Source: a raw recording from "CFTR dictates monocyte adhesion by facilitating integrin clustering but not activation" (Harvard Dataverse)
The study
The authors ask how CFTR, the channel mutated in cystic fibrosis, bears on monocyte adhesion and on integrins, the adhesion receptors. One assay films monocytes in a flow chamber, with or without the chemokine CCL2 and with 0, 10 or 50 µM CFTR inhibitor.

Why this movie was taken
It is one of many short fields recorded over three experiment days to compare these conditions. Here there is 10 µM CFTR inhibitor (compound and timing not recorded) and no CCL2 (inferred from the folder label). The paper describes a chamber coated with P-selectin and ICAM-1. The monocytes' source, shear stress and time since flow began are unknown. "Adherence" names the assay, not what each cell does. Single panel, transmitted light with DIC-like relief; nothing is fluorescent, so integrins cannot be seen. Dark bands at top and bottom appear to be the channel walls. Flow runs right to left (inferred). 30 raw frames, 0.1 s apart, 0 to 2.9 s (rate inferred; no printed clock); about 0.97 µm per pixel (inferred). Fixed contrast, no registration. Cell density varies between fields, so one field cannot give a treatment effect.

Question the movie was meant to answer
How do monocytes in this field behave under flow with the inhibitor and without CCL2, and does each cell move or stay in place over about 3 s?

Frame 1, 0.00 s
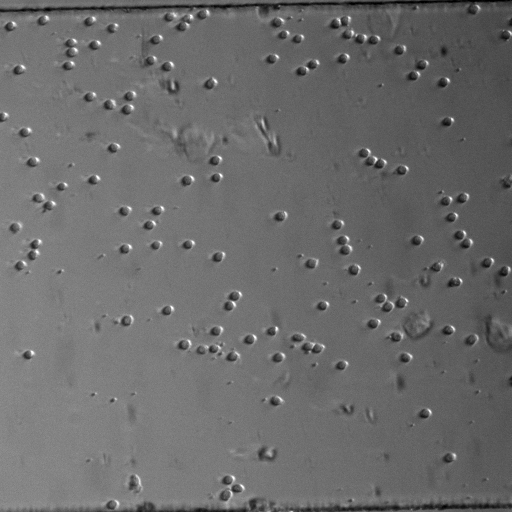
Monocytes lie on a flow-chamber floor that stands in for inflamed endothelium, coated according to the paper with P-selectin and ICAM-1. In other work, PSGL-1 on the monocyte forms fast, short-lived bonds with P-selectin, so flow makes the cell tether and roll. Firm arrest needs β2 integrins such as LFA-1 to shift to a high-affinity state and hold ICAM-1. CCL2, acting through CCR2, normally triggers that shift by inside-out signalling. Here CCL2 is absent, so any holding would rest on selectin bonds, on integrins that are already active, or on integrins switched on by P-selectin itself: in neutrophils, PSGL-1 engagement activates nearby β2 integrins in under a second (PMC9692129). The inhibitor probes whether CFTR, an anion channel, influences this adhesion, though one field cannot show a treatment effect.

A little over a hundred cells share nearly the same sharp focus, which suggests they are at or very near the coated surface rather than carried in the stream above it. They are compact and round, with no obvious spreading or leading edge, as expected of rolling or recently arrested monocytes. Many are single, while others sit in pairs and short strings, perhaps because captured cells help catch later ones, or because they arrived clumped. A still frame cannot separate rolling from arrest; displacement along the flow would.

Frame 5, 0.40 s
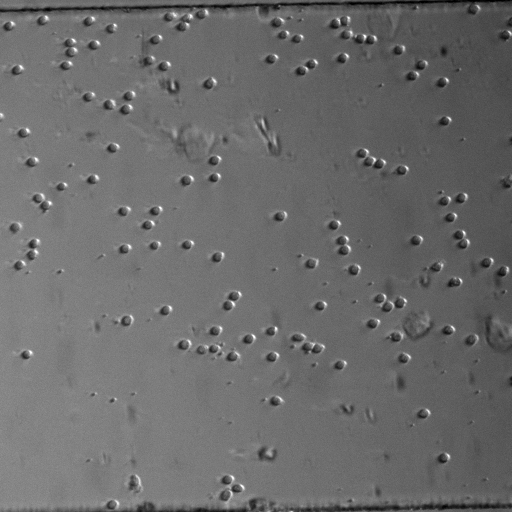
Most of these monocytes are rolling rather than firmly arrested, but very slowly. Over 0.4 s a typical mover, single or clustered, shifts about 1 µm downstream, roughly 2–3 µm/s, while the debris on the floor stays put, which rules out stage drift. This slow creep fits P-selectin bonds forming at the front of each cell as they break at the rear, although bonds and cell rotation are not visible here.

Speeds differ between neighbours. Two isolated cells travel nearly 6 µm (about 14 µm/s) in steps of 1–2.5 µm, probably because they are held by fewer or weaker bonds. Other cells do not measurably move, including several in the lower central cluster. These may be held by active integrins, by longer-lived selectin tethers or by surface debris, and 0.4 s is too short to call them arrested. One cell gains about 3 µm on its stationary neighbour, so clusters can tighten simply because their members roll at different speeds. No cell visibly spreads.

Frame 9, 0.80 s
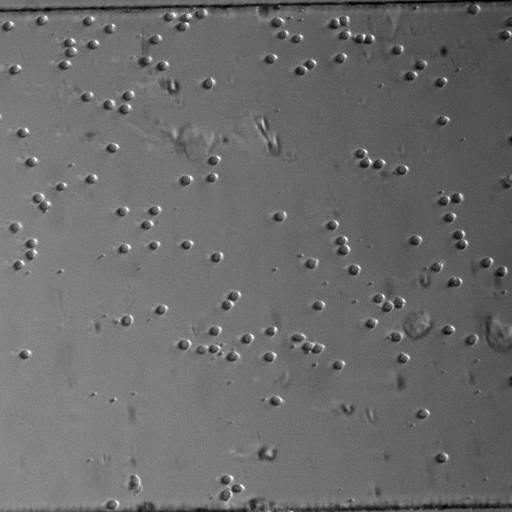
The two populations persist: most monocytes keep rolling at about 2–3 µm/s, while a minority holds against the flow. Much of the lower central cluster has now stayed put for 0.8 s, as have several single cells. That persistence makes a momentary selectin pause less likely, but it cannot separate integrin–ICAM-1 arrest from multiple long-lived tethers or snagging on the debris that touches some of them.

Among the rollers, two cells cover about 4 µm. One does so in small steps; the other makes most of its advance, 2.7 µm, in a single 0.1 s step and so closes on a slower neighbour. Such a lurch would fit a load-bearing bond breaking before new ones catch the cell; in neutrophils rolling on P-selectin, each tether break produces a forward microjump (PMC4928115).

In a short string, the middle monocyte advances 3–4 µm and outpaces both neighbours, drawing away from the one behind and sliding nearly 2 µm sideways around the leader. This string is therefore not a rigid aggregate; its cells are probably tethered to the floor separately. All remain compact, with no visible spreading.

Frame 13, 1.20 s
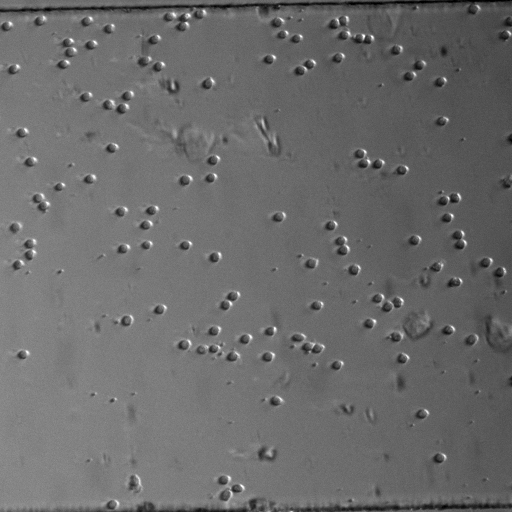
Most monocytes are still rolling slowly, but one shows how loosely some are held. This isolated cell, nearly still until 0.90 s, advances about 7 µm by 1.20 s in three successive steps of 2–3 µm, over 20 µm/s. It blurs at 1.10 s, then is sharp again slightly downstream at 1.20 s, probably because tethers failed and it slid or briefly lifted before new bonds caught it. Its outline softens more along the flow than across it, which favours motion during the exposure, but a small change of height is not excluded and full detachment is not proven. The quick return to sharp focus would fit P-selectin's fast bond formation.

A second fast roller covers about 4 µm in small steps and narrows the gap to its slower neighbour.

The holding minority persists: much of the lower central cluster and several single cells have now resisted flow for 1.2 s. In the trio beside the lower channel wall, one monocyte creeps about 2 µm while its two companions stay put, so grip is set cell by cell even within a group. No roller clearly converts to lasting arrest, and none spreads.

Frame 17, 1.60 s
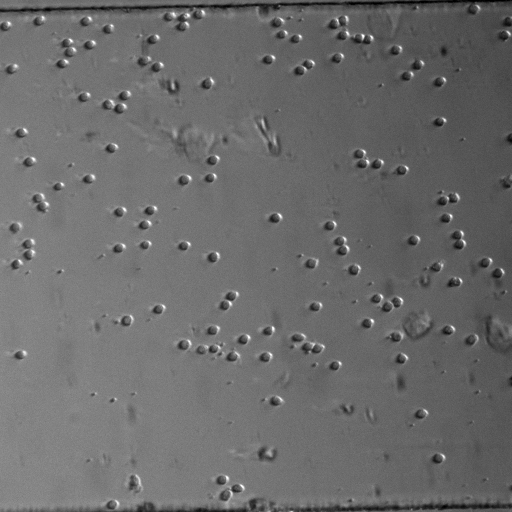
Rolling continues without any obvious new arrest: most monocytes still creep about 1 µm in 0.4 s, and none repeats the earlier 7 µm slide. The largest advance, about 4 µm by an isolated cell, is uneven. It barely moves for 0.2 s, covers more than half the distance between 1.40 and 1.50 s, then slows again. This stop-and-go fits a load-bearing tether that holds, breaks and is replaced, though passing a sparse patch of coating could look similar. A second isolated cell slips about 2 µm in the same 0.1 s, but the typical roller does not speed up, so a flow pulse is an unlikely cause.

Neighbours again differ in grip. In one small group, two upstream monocytes advance about 2–3 µm and close on a leader that moves only about 0.5 µm, with no sign of pushing it along. In a touching pair just upstream of the lower central cluster's top edge, one cell gains about 1 µm on a slower partner.

Much of the lower central cluster and several single cells have now held for 1.6 s while staying compact. Lasting attachment grows likelier, but integrin–ICAM-1 bonds remain an inference, since some touch debris.

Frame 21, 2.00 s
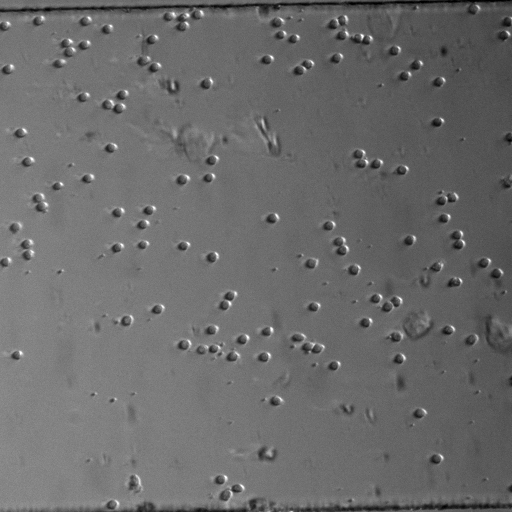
Rolling stays slow for most monocytes, but one lurches. The cell just downstream of a touching pair, near the outflow end of the field, hardly moves until 1.70 s. It appears as a streak at 1.80 s, then is sharp again by 1.90 s and slowing, about 11 µm downstream in total by 2.00 s. Some 9 µm of that comes within 0.2 s, roughly 45–50 µm/s. Its last tethers probably broke and new ones, plausibly P-selectin–PSGL-1, soon caught it. The streak lies along the flow, so motion explains much of the blur, though a brief lift remains possible. The pair creeps only 1–2 µm, so the failure was local to that cell.

Smaller slips are scattered: one monocyte takes its longest step before 1.70 s, another, near the upper wall, moves about 5 µm with its longest step beside the lurch in time, and a third takes half of its 3 µm advance after 1.90 s. The typical roller keeps the same pace through all of these, which fits individual tether failures better than a flow pulse.

Much of the lower central cluster still holds after 2 s, without visible spreading.

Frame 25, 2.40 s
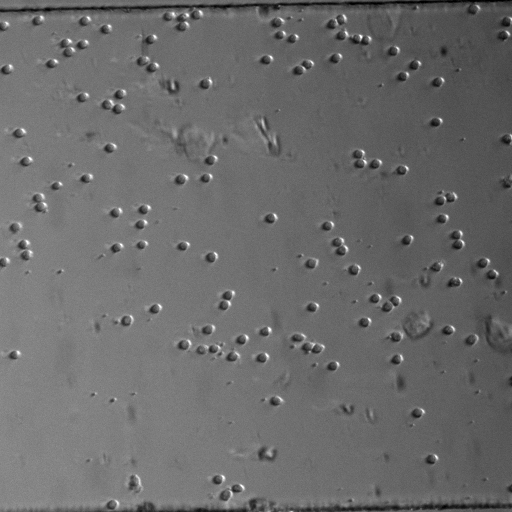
Rolling carries on, with no slip as long as the last lurch: most monocytes still creep about 1 µm. The quickest, beside a loose trio near the upper wall and toward the outflow end, covers about 7 µm (roughly 17 µm/s) while the trio moves 1–2 µm at most. It goes in two slips of 2–3 µm with shorter steps between. Its tethers are probably breaking and reforming quickly enough to prevent a long slip, which fits P-selectin–PSGL-1 bonds with few in place at once; sparser local coating could do the same. Elsewhere, one monocyte moves about 5 µm in even steps of 1–1.5 µm and draws almost level with a neighbour that rolls less than half as far.

In the lower central cluster, one monocyte advances 3–4 µm past companions that have now held for 2.4 s, so those cells stay put under flow that moves a cell beside them. Shelter from flow therefore looks a poor explanation, but active integrins, durable selectin tethers and debris remain possible. No roller clearly arrests, and none spreads.

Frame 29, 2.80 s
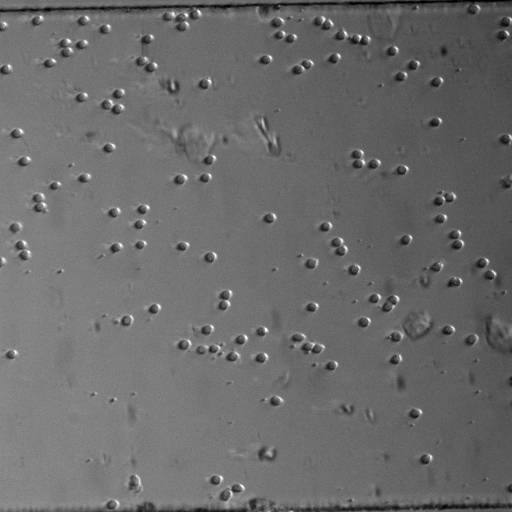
Most monocytes are still rolling slowly, but in a touching pair near the upper wall one cell lets go and swings past its partner. The pair barely moves until 2.50 s. At 2.60 s the upstream cell appears faintly both at its old place and downstream of its partner, and by 2.70 s it is sharp there, about 20 µm along (near 100 µm/s), while the partner, which stays distinct throughout, advances only about 4 µm. The upstream cell probably lost its last floor tethers and was caught again, plausibly by P-selectin–PSGL-1. The two cells touch both before and after, so it may have pivoted on a bond to its partner. A doublet tumbling as a unit fits less well, because the partner would then have faded too. A monocyte just beside them barely moves, arguing against a flow surge.

An isolated cell near the lower wall covers 5–6 µm, with one longer step of about 2.4 µm. In the lower central cluster the earlier mover slows to about 1 µm, and another cell advances 3–4 µm.

Their companions have now held for 2.8 s, still compact. Over this short record, slow rolling dominates, a minority holds without a known cause, and no roller clearly converts to lasting arrest.

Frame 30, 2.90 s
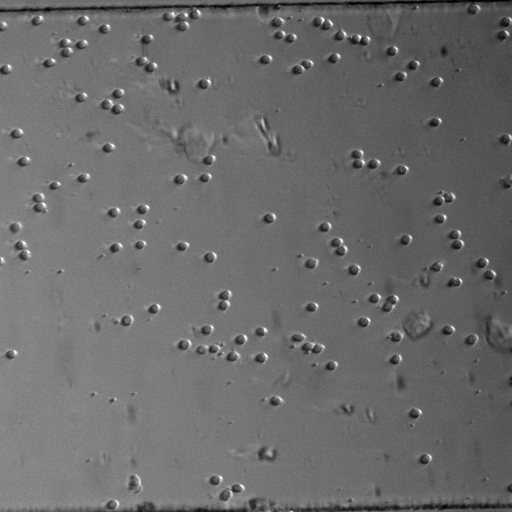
The monocytes change little in this last 0.1 s: the rollers typically creep about 0.25 µm and none more than about 1 µm, none lurches or visibly detaches, and debris on the floor stays fixed. Steps this small continue the slow downstream drift of earlier intervals. The cell that swung past its partner near the upper wall makes no second jump but still creeps about 1 µm, faster than most, so its new tethers slow it without arresting it.

Several monocytes in the lower central cluster have now resisted flow for the full 2.9 s, still round. Without CCL2 here, some integrins could already be active or be switched on by selectin binding, but durable selectin tethers or snagging on debris remain possible.

So in this field most cells roll slowly, a few slip and are recaptured, and a minority hold. Whether CFTR inhibition shapes that mix needs matched fields without inhibitor, and longer tracking.

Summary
Monocytes on P-selectin and ICAM-1 normally roll on brief PSGL-1–P-selectin bonds, which form at the front of the cell and break at the rear. They arrest when activated β2 integrins hold ICAM-1, a step that CCL2 can trigger. That trigger is absent here, although in neutrophils P-selectin binding alone can activate nearby β2 integrins within a second (PMC9692129). Bonds cannot be seen in this movie, so cell motion is the evidence.

From 0.00 to 2.90 s most of the roughly 110 cells crept downstream at about 2–5 µm/s (median 3) while floor debris stayed fixed. A few ran at 10–20 µm/s for a time. Some slipped and were caught again: one cell slid about 7 µm and blurred near 1.10 s, one streaked about 9 µm around 1.80 s, and one member of a touching pair swung about 20 µm past its partner between 2.50 and 2.70 s. The typical rolling pace did not change during these slips, so local tether failure explains them better than a flow surge. Somewhat more than a fifth of the cells (25 of 113) held throughout. All stayed compact, and no roller clearly converted to lasting arrest.

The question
The movie answers the descriptive question clearly for most cells: with inhibitor and without CCL2, most monocytes move and a minority stay in place. Comparing 0.00 with 2.90 s shows typical advances of about 5–14 µm, against no measurable shift in several lower central cells. The frames at 0.80, 1.60 and 2.40 s show that both behaviours persist. The fast slips depend on the 0.1 s frames around them.

It only partly answers why cells stay. Integrin arrest, durable selectin tethers and snagging on debris all remain possible, and 3 s is short. It cannot show whether CFTR inhibition changes adhesion. In other fields of the same day, about 40% and 19% of cells held with this inhibitor dose, and about half in two sparser fields without inhibitor. The spread within one condition and the differences in density make that a hint only.

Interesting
First, holding is concentrated in the lower central part of the field, where about half the cells hold, against 2 of 36 nearest the upper wall. Patchy ICAM-1, P-selectin or debris could favour holding there. I am confident of the pattern and unsure of the cause. Staining the coating after filming and reperfusing fresh cells, with and without β2-blocking antibody, would test it.

Second, slipping monocytes return to slower rolling within about 0.1–0.3 s. Fast recapture by P-selectin would limit losses to the stream. I am confident of the slips, less so of whether cells lift off. Kilohertz imaging at several P-selectin densities, with PSGL-1 blocked as a control, would help.

Third, the monocyte that swung past its partner touched it both before and after. Some monocytes may bind one another, perhaps through PSGL-1 and L-selectin, so that a slipping cell pivots on its neighbour. My confidence is low, because a free cell could pass and be caught there by chance. Faster imaging of differently labelled cells, with L-selectin blocked, would separate these.

